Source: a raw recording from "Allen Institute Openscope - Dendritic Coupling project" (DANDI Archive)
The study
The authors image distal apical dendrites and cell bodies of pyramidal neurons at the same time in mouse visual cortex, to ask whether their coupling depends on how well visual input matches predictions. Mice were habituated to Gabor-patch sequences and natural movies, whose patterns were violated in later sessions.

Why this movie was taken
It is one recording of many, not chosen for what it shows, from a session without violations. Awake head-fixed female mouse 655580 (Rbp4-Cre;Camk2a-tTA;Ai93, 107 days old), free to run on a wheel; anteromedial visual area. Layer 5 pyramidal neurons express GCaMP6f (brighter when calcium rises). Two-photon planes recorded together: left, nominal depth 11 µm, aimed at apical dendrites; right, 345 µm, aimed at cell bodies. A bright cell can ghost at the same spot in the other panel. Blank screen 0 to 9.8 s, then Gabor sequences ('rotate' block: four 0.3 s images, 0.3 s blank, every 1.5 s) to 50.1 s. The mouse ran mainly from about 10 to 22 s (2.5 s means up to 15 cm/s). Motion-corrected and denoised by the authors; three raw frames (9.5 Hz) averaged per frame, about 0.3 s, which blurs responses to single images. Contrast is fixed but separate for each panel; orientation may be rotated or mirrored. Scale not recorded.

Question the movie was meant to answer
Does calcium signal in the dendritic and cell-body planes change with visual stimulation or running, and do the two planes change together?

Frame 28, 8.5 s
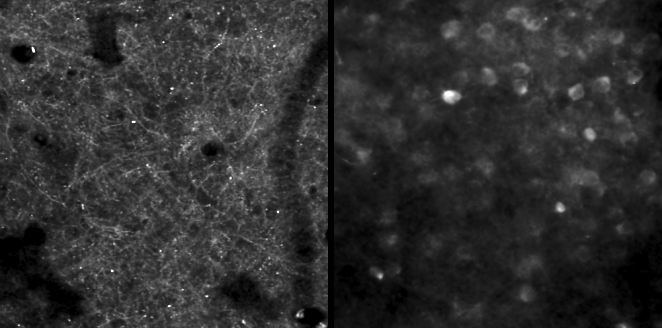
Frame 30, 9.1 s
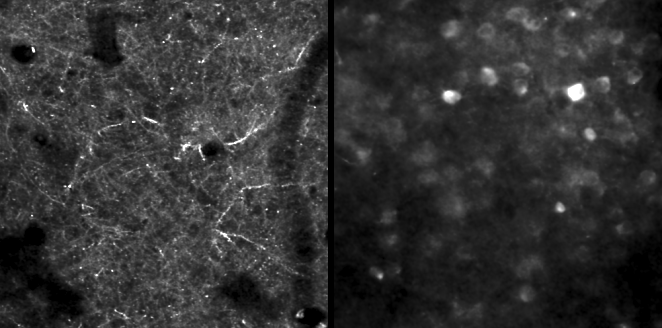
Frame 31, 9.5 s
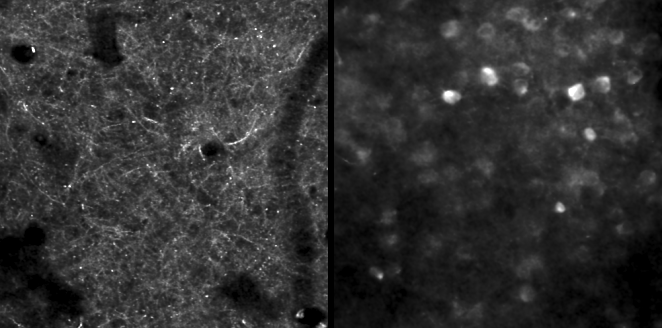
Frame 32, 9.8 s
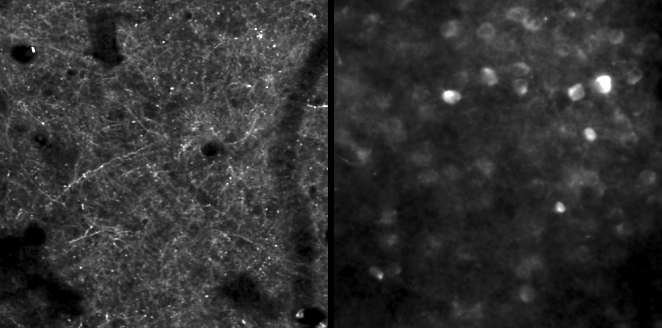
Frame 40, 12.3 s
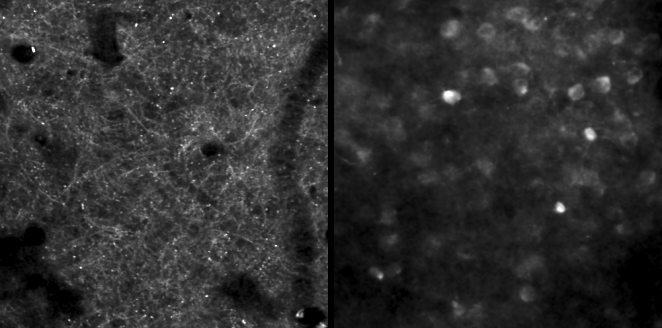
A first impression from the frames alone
The same four separated layer 5 somata are active together twice, about 20 s apart, in different conditions. At 2.8 s (blank screen, before the run) the angular, far-right ring, upper-left and lower-left somata are bright together. At 22.1 to 23.0 s (Gabors on, run ending) cells at the same four positions are bright together again, with added lower-edge cells. Most other somata stay dim both times. Recurrence of one set across such different conditions suggests an internally organised ensemble or common input, not a stimulus response. Membership is loose: the angular soma burst at 9.1 s without the other three, and the ring and the upper-left cell also fire apart. Neither joint event brings a widespread tuft surge, so the shared drive may arrive mainly outside the visible tufts.

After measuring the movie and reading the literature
Four deep neurons lit up together three times
In one mouse, four well-separated deep-layer neurons in visual cortex lit up together twice within 50 seconds, once facing a blank screen and once during patterned images, and once more three days later during a natural movie, though each usually also fires without the full group and what drives them is unknown.

What could not be tested comes first. Onsets at the raw 9.5 Hz rate, event rates over the full session, and pupil, face or whisker movement were not available. One test came out against the claim: in the P108 clip of the same field there is no joint event, and the only two episodes of these cells, one each in the upper-left and ring cells, are solo.

Layer 5 pyramidal cells send the cortex's output, so groups that repeatedly fire together may act as units. The first reader saw four separated cell bodies bright together at 2.8 s and near 23 s. The pixels confirm it. In the first event three rise in one 0.3 s frame and the fourth one frame earlier; the second runs over about a second, with the clipped angular cell bursting again at frame 74. Of 15 cell-episodes, 8 belong to the two joint events and 4 are solo.

The four were picked by eye, so the fair test asks how large a group two separate moments share: 4, against 1.8-2.3 expected (P 0.001-0.015). With a looser window it fades (P 0.04 and 0.23).

At P110, with the cells fixed in advance and re-found by registration, they are again correlated, mean 0.48 (P 0.0003 against shifts, 0.008 against random active quads), whichever cell is left out. They have one all-four event, significant at strict timing but not at +-1 frame (jitter P 0.007, 0.08); it carries the upper-left cell's link to the angular and ring cells. Two further cells join it.

Averaging three raw frames can make staggered onsets look simultaneous, and the authors' denoising may smear them in time; neither is likely to light four distant cells together. The excerpts were not chosen for this, but 50 s holds few events.

The co-activity is seen; its cause is not. A Gabor response is unlikely: one event is on blank screen, the other in 1 of 26 sequences. Arousal or movement, and at P110 the film, remain open. The idea that input arrives outside the visible tufts is untested: the dendritic plane rises without a surge, tufts cannot be matched to these somata, and layer 5 somatic events that fade before the tuft are known (PMC6974354).

Recurring groups lasting days are established for layer 2/3 (PMC8376248). What is left is a small case, four cells in layer 5 of AM in one mouse.

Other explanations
1. Arousal or movement (whisking, posture, running offset) as the shared drive: about 45%; overlaps with the main explanation and is untested, as there is no pupil or face signal. For: event 2 is near the run's end. Against: 2.5 s mean running is 0 at event 1 and at the P110 event.
2. Chance overlap of active cells: about 20%. For: post hoc choice, 1 s stagger, loss of significance with looser windows, P108. Against: corrected P 0.001-0.015 and the P110 correlations.
3. Response to one stimulus: under 10% in this movie. At P110 a response to a film frame or to the change of playback direction is possible; the switch time was not available.
4. Motion, focus or ghosting: under 5%; shifts <=0.1 px, the four also fire apart, and other cells stay flat. A focus proxy dips at event frames (0.91-0.95 against median 0.98 here; 0.80 at P110 frame 51), which I attribute to glow from very bright cells.
5. Averaging and denoising: cannot create four separate bright somata, but can merge onsets (see full report).

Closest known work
PMC8376248 (opened, passages) is nearest: co-active groups of layer 2/3 neurons in mouse visual cortex, spontaneous and evoked, tested against circular shifts over 5 min recordings; about 54-72% of day 1 ensembles are stable and about 68% of their neurons preserved. Same: recurrence across conditions and days with partial membership. What is left as new: layer 5, area AM, four cells in short clips of one mouse.
PMC10860604 (opened, passages): layer 5 somata tracked over days with Gabor sequences in V1; single-ROI responses in what was read.
PMC6974354 (opened, passages): at least 40% of layer 5 somatic transients attenuate toward the distal tuft; single cells in V1, an ordinary reason for somatic events with little tuft signal.
PMC11015011 (not opened; abstract): visually driven ensembles with activated and inactivated members.

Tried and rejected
Motion and focus. ANG clipping, handled with its ghost. ROI size and neuropil weight do not matter. Dependence on any one cell: none. Removing both event windows here leaves mean r 0.38, P 0.001, though window edges may keep decay. Field-wide stability of pair correlations: r 0.21, P 0.016 with the four, 0.06, P 0.27 without; P108 r 0.13, P 0.14. Tuft silence: lit left-panel pixels per 10,000 were 215 at frame 10 and 204-264 at frames 72-74, against a clip median of 75, 590 at frame 31 and 454 at frame 148; raised without a tuft-wide surge, but tufts cannot be assigned to these somata. Two small bright spots (s12_10, s238_13) follow the group in both clips; whether they are processes or ghosts is unresolved, and they are not counted.
Not possible here: raw-rate onsets, full-session event rates, pupil or face video, and playback switch times.

